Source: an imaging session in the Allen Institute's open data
# A motor cortex neuron that earned water with its resting glow, and dimmed when the mouse licked

One neuron in the motor cortex of a thirsty mouse was put in charge of a water spout. The brighter the cell's calcium signal, the faster the spout slid towards the mouth. The mouse collected water on 84 of 98 trials, and for a stretch of thirty trials it got steadily faster. This looks like an animal learning to fire a chosen cell.

The cell itself gives little sign of that. It burst no more often during the task than it had at rest, and its bursts supplied only about a tenth of the spout's travel. The rest came from the steady fluorescence between bursts, called here its glow. The glow had a life of its own. It wandered over minutes, producing most of the improvement and a run of failures. It also sank by about a tenth nearly every time the mouse licked, so that reaching for the water put a brake on the spout that carried it.

## The circuit and the task

Layer 2/3 of motor cortex is a recurrent network that combines sensory input with signals about the animal's own movements and passes the result to the deeper output layers. Mice can learn to control single cells in it. In the published version of this task, the chosen or "conditioned" neuron became more active within tens of trials, and more so than most of its neighbours. Brief bursts drove the spout, and most of the travel came in the last second before reward (Daie and colleagues, 2026, bioRxiv preprint).

Here, 34 hand-picked cells were imaged 58 times a second, 150 micrometres deep in primary motor cortex. The mouse was a three-month-old male, six days into water restriction and so probably early in training. It carried a Cas9 transgene, but the records name neither the calcium indicator nor a cell type. About 100 seconds of rest and a one-minute first attempt preceded the 20-minute run described below.

Each trial began with a sound. The spout then had 10 seconds to travel 7 mm, after which a lick released water. After a reward, the next trial could not start until the cell had stayed below a set brightness for 0.2 seconds. The gain, meaning spout speed per unit of brightness, was cut to 68% of its starting value at trial 14 and to 49% at trial 44. The conditioned neuron's recorded brightness predicts the spout's travel times closely (correlation 0.95).

## The glow moved the spout

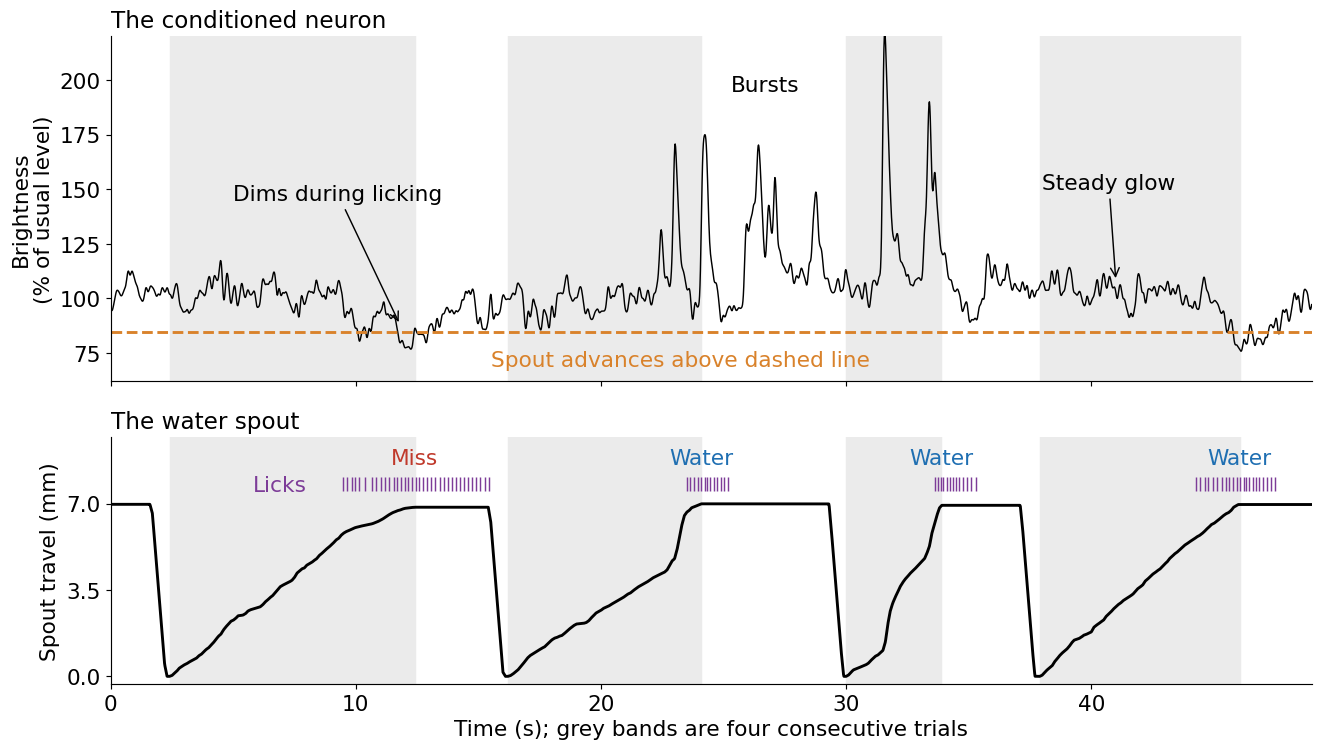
The conditioned neuron was an active cell. It produced 170 bursts, meaning brief calcium transients that presumably reflect one or several spikes. A typical burst raised its brightness by 27%, and the largest more than doubled it. Large isolated bursts were only about 0.17 seconds wide at half height. The middle two trials in the figure show what they could do: the spout lurches forward with the big ones.

The first and last trials in the figure are more typical. The spout creeps at an even pace while the cell does nothing visible. The cause is the threshold. In the published task it lies at the cell's median resting brightness. Here it began near the cell's usual level, but after the first attempt it was set 15% below that level, and the cell exceeded it 86% of the time.

Bursts accounted for 8% of the spout's travel, or 19% if every brief upward flicker is counted. Even on their best trial they supplied only about half. Thirty of the 84 rewarded trials contained no detectable burst. A simulated spout driven by the real signal earns 80 rewards, and with all bursts deleted it still earns 71.

The resting cell would have done at least as well as the working one. Its activity before the task, replayed at the hardest gain, brings the spout home on 99% of attempts, in a median of 6.7 seconds. The mouse managed 75%, with a median of 9.0 seconds. Much of that lead arose because the cell was 5% brighter at rest. Without this advantage the replay takes about 8.4 seconds and succeeds 80 to 89% of the time, a margin too small to trust from so short a rest.

The glow is probably a mixture of the indicator's resting fluorescence, light from surrounding axons and dendrites, and spikes too small to resolve. With the threshold just beneath it, small changes were magnified: a 5% change in glow altered the spout's speed by roughly a third.

## A learning curve with little sign of learning

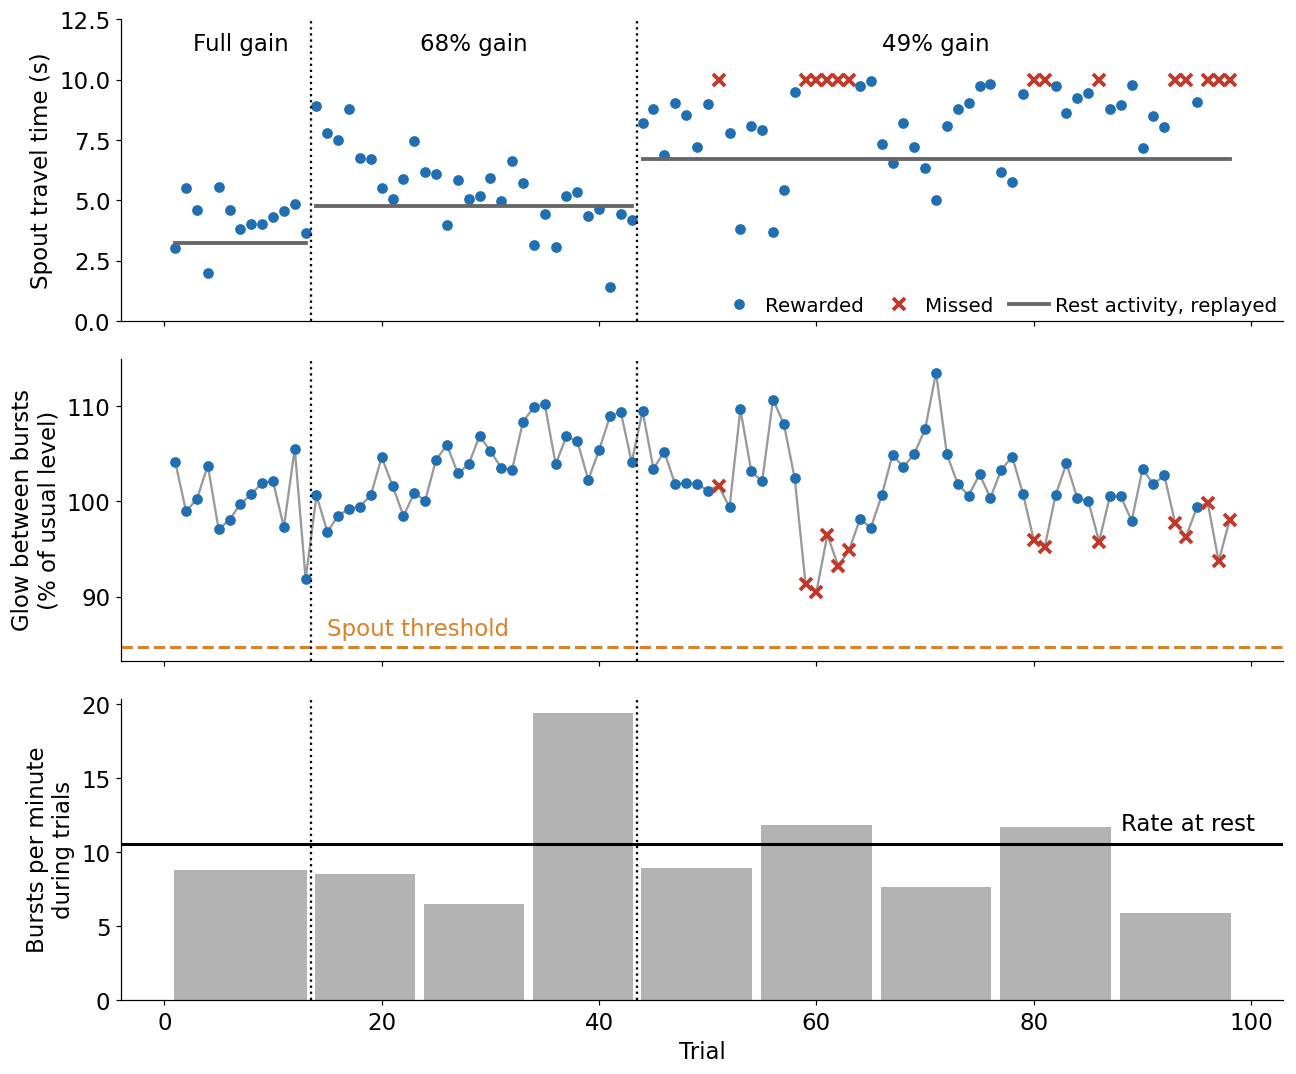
Travel time roughly doubled at each cut in gain, from 4.3 to 7.9 seconds and from 3.8 to 8.3 over the five trials on either side, although the cuts alone should have added only 40 to 45%. The neuron answered neither cut with a surge of bursts. After the first, however, performance recovered smoothly. Median travel time fell from 7.1 seconds in the first ten trials at the new gain to 4.4 seconds in the last ten.

About three quarters of the added drive came from the glow, which rose by 6.6%, as much between trials as during them. The typical neighbour brightened by only 1 to 2%, so the image as a whole had changed little. Yet two neighbours with no control over anything brightened more than the conditioned neuron did. A drift of this size needs no reward to explain it.

After the second cut there was no lasting recovery, and all 14 misses fell in this final block. Travel time followed the glow, the spout's main source of drive (rank correlation −0.87), more closely than the burst rate (−0.44). At one point the glow sagged by up to 10% for about a minute, and the mouse missed five trials in a row. The other cells as a group held steady, but one lost almost a quarter of its brightness as the sag began, which hints at a local shadow. When the glow returned, so did the water.

Bursting changed little overall. The cell produced 10.6 bursts a minute at rest, 9.5 during trials and 7.4 between them. The difference between trials and intervals was within chance.

Some observations do point towards learning. Late in the recovery the burst rate rose from 8.5 to 19 a minute, although that rests on 10 and 13 events (p = 0.06). Large bursts were twice as common in the second half of the run as in the first, 38 against 18 (p = 0.08), though no more common than at rest. A slow rise in unresolved firing would also look like a rise in glow. Learning is therefore not excluded, but the burst rate fell back to 9 a minute in the final block, when bursts would have helped most.

A plausible reason is that the circuit had little to learn from. Reinforcement can strengthen a pattern only if outcomes are better with the pattern than without it. For the first 43 trials, water would have come every time without bursts, typically just 0.4 seconds later.

## Licking put a brake on the spout

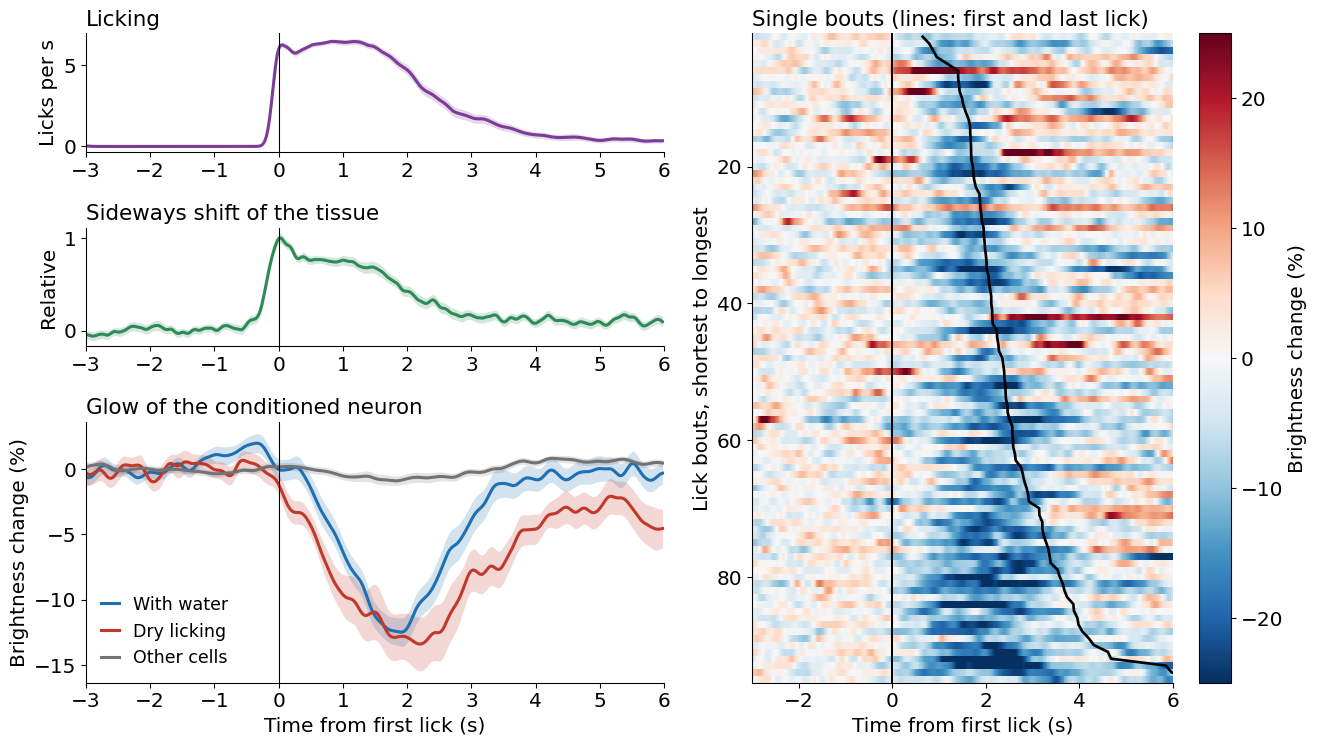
The mouse did not wait for the spout to arrive. On 83 of 84 rewarded trials its tongue made contact early, typically with just over a millimetre still to go and 1.2 seconds before the water. It then licked the dry spout six or seven times a second.

The conditioned neuron dimmed in 89 of 95 well-separated lick bouts. Its glow was halfway down 0.9 seconds after the first lick and reached bottom at 1.9 seconds. Around that trough it averaged 11% below its earlier level, whereas randomly timed comparisons stay within about 2%. Longer bouts held it down for longer, and it was halfway back about 0.6 seconds after the last lick. No other cell dimmed as much. The other 33 ranged from 7% dimmer to 9% brighter, partly through tissue motion, and nearly cancelled on average.

Water was not required. The dip was 12% in the 23 bouts that stayed dry for at least their first 2.5 seconds, and 8% in the 15 that never brought water at all. Nor did it fade: it was 11% in the first third of the run and 14% in the last.

Because the threshold was so close, this modest dimming cut the speed command by a third during dry licking, and by about half around the trough. Water usually came before the trough, so a typical rewarded trial lost only 0.2 seconds. On slow trials, however, the result was a trap. The spout came within reach well before it arrived, the mouse began to lick, and the spout slowed further. In three misses the mouse licked for about three seconds and time ran out with the spout less than 0.2 mm short, having lost an estimated 0.9 to 1.7 mm to the dimming. In the other eleven misses the spout was already too slow.

## The dimming is part silence, and perhaps part shadow

The dullest explanation is that licking pulls the cell out of view. Licking did shift the tissue sideways, by 2 to 3 micrometres on average. But that shift, timed from its effect on the neighbours' brightness, was complete by the first lick, almost two seconds before the trough. The conditioned neuron was also unusually indifferent to sideways displacement. When the microscope's tracking moved its measuring windows by about 5 micrometres, this cell's signal changed by 3% or less, while another's jumped by 27%. A dip of 8 to 11% remained after allowing for estimated motion, and it was as deep in bouts that barely moved the tissue as in those that moved it most.

The cell really did fire less. Its bursts fell from 10.5 a minute during the spout's approach to 4.5 during licking, a drop never matched in 2,000 time-shifted comparisons. The drop holds when bursts are judged against the dimmed background. Such suppression has precedent: in whisker motor cortex, about half of layer 2/3 neurons reduce their firing as movement starts (Sreenivasan and colleagues, 2016, Neuron). Local inhibition or a withdrawal of excitation could do the same here.

Lost bursts cannot be the whole story, because the dip lies in the glow between them. It also develops over seconds, in a cell whose large transients come and go in a fraction of one. That slow course suggests blood. Even brief movements dilate cortical arteries, with a peak within a few seconds (Zhang and colleagues, 2022, Neurophotonics). Blood absorbs light, and neurons filled with a fluorescent protein that is insensitive to activity still change brightness with behaviour, in step with vessel size (Yogesh and colleagues, 2025, eLife).

My guess is that licking both quiets this neuron and widens a vessel lying over it. No vessel was measured, and a gradual loss of steady, unresolved firing remains possible. Other, unrecorded movements may dim the cell too, since 12 of its 106 deep dips came without a lick on the spout and similar dips occurred at rest. If the guess is right, part of what steered the spout was the local circulation.

## The neighbours marked the start of each trial

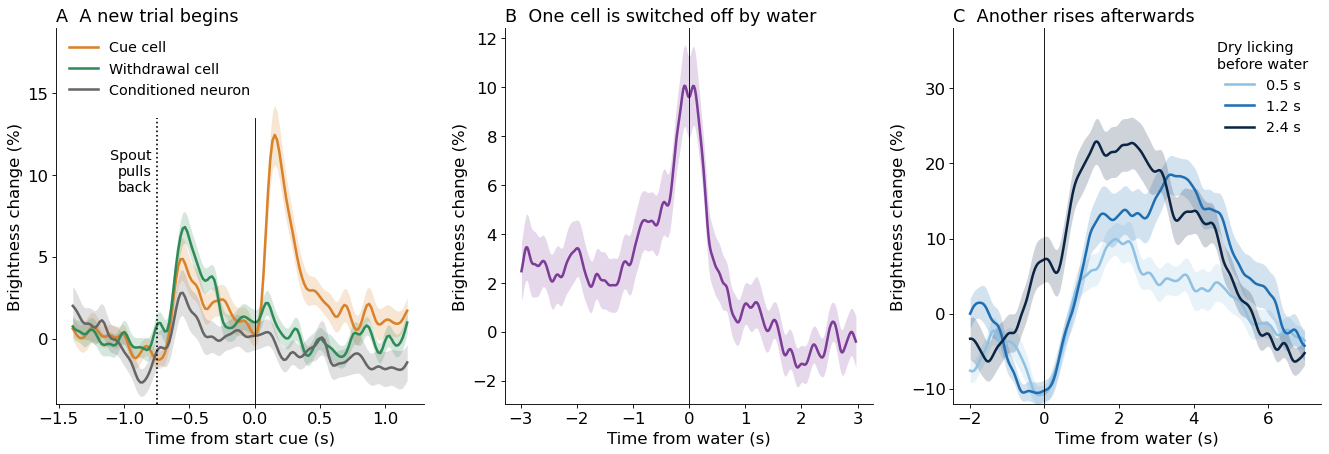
While the conditioned neuron drifted, other cells followed the events of the trial. The spout pulled back about 0.75 seconds before each start cue, and this withdrawal engaged more of them than the cue did. It excited seven of the 34 cells and suppressed three, by 2 to 5%. The cue, which came as the spout began to advance, excited three. These counts include only responses that beat chance both with and without an allowance for motion.

The responses were fast (panel A). The clearest cue cell reached half its peak about 0.1 seconds after the sound and peaked near 12%. The clearest withdrawal responses reached half height in about 0.15 seconds. Only one cell clearly answered both events. The conditioned neuron did not respond to the cue, and its dip just before the withdrawal follows from the rule that trials waited for it to be dim.

This patch of cortex therefore had notice of each trial before the sound announced it. The signal probably arrives through touch or the noise of the motor, though a quick movement of the face in reaction to either could produce it too.

## The network quietened after water, and one cell rose

Reward was mainly followed by less activity. Among the 22 neighbours with clear calcium transients, the rate was 3.4 a minute per cell during the approach and 3.6 during dry licking. From 0.3 to 1.5 seconds after water it was 2.1. Eighteen of the 22 were quieter then than during the approach, and the group produced 78 transients where chance predicts 117 (p < 0.001). The rate recovered only partly between trials, so some of the drop may simply mark the trial's end.

The quieting did not simply reflect time spent licking. At the same point in a bout, and with the same change in lick rate, the neighbours dimmed by 1.4% if water had just come and brightened by 0.7% if it had not. One cell showed the switch sharply (panel B). It climbed to about 10% above baseline as the mouse worked at the dry spout, then lost most of that within half a second of the water.

Such cells may be involved in reaching for the spout, an effort that ends when drinking begins. The tissue itself sprang partly back at that moment, which suggests a change in the posture of the jaw or tongue. A change of movement is thus at least as likely a cause as a signal about reward itself.

Another cell, among the least affected by motion, behaved in the opposite way (panel C). It dimmed by 9% as licking began, then rose to about 16% above baseline and stayed high from 0.7 to 5 seconds after the water. Its level reflected how long the mouse had been licking. After about 0.5, 1.2 and 2.4 seconds of dry licking it reached 7, 13 and 21% (rank correlation 0.44). The relation survived allowance for trial length, time in the session and motion.

This is not a pure reward response. In long bouts the rise began before the water, and it also followed fruitless licking on missed trials. The cell may carry a slow record of recent licking, perhaps through a rebound from inhibition or a modulatory input that builds up during the bout, though a signal this slow could also be vascular. Its level did not reliably predict the speed of the next trial.

## Little carried over between trials, and much from rest

Failures came in runs. In the final block, 8 of 13 trials after a miss were also misses, against 6 of 42 after a success. This could pass for discouragement, but the conditioned neuron burst at the same rate after either outcome, 9.1 and 9.3 times a minute. The slow wandering of its glow is the simpler explanation. At most one of the 34 cells changed its cue response after a miss, although with so few misses a small effect could have escaped notice.

The network's resting character, by contrast, persisted through the task. Cells that were busy at rest stayed busy (rank correlation 0.86 across the 23 with clear transients), and their mean rate changed little. Pairs that fluctuated together at rest also did so during the task, with a correlation of 0.81 between the two patterns.

Part of that resemblance is mechanical. The strongest shared fluctuation in both states closely matched each cell's sensitivity to focal depth, and motion accounted for about 30% of a typical cell's variance. With estimated motion removed, the resemblance between rest and task fell to 0.62. What remains is consistent with a stable set of shared inputs and local connections, although shared background light would contribute as well.

These are 34 selected cells in one mouse on one day, and they do not challenge the evidence that motor cortex can learn this task. They show a network that registered the withdrawing spout, the cue, the licking and the water while keeping much of its resting organisation. The one neuron on which everything depended was under little pressure to fire differently until the final block, and even then it burst no more often than at rest.

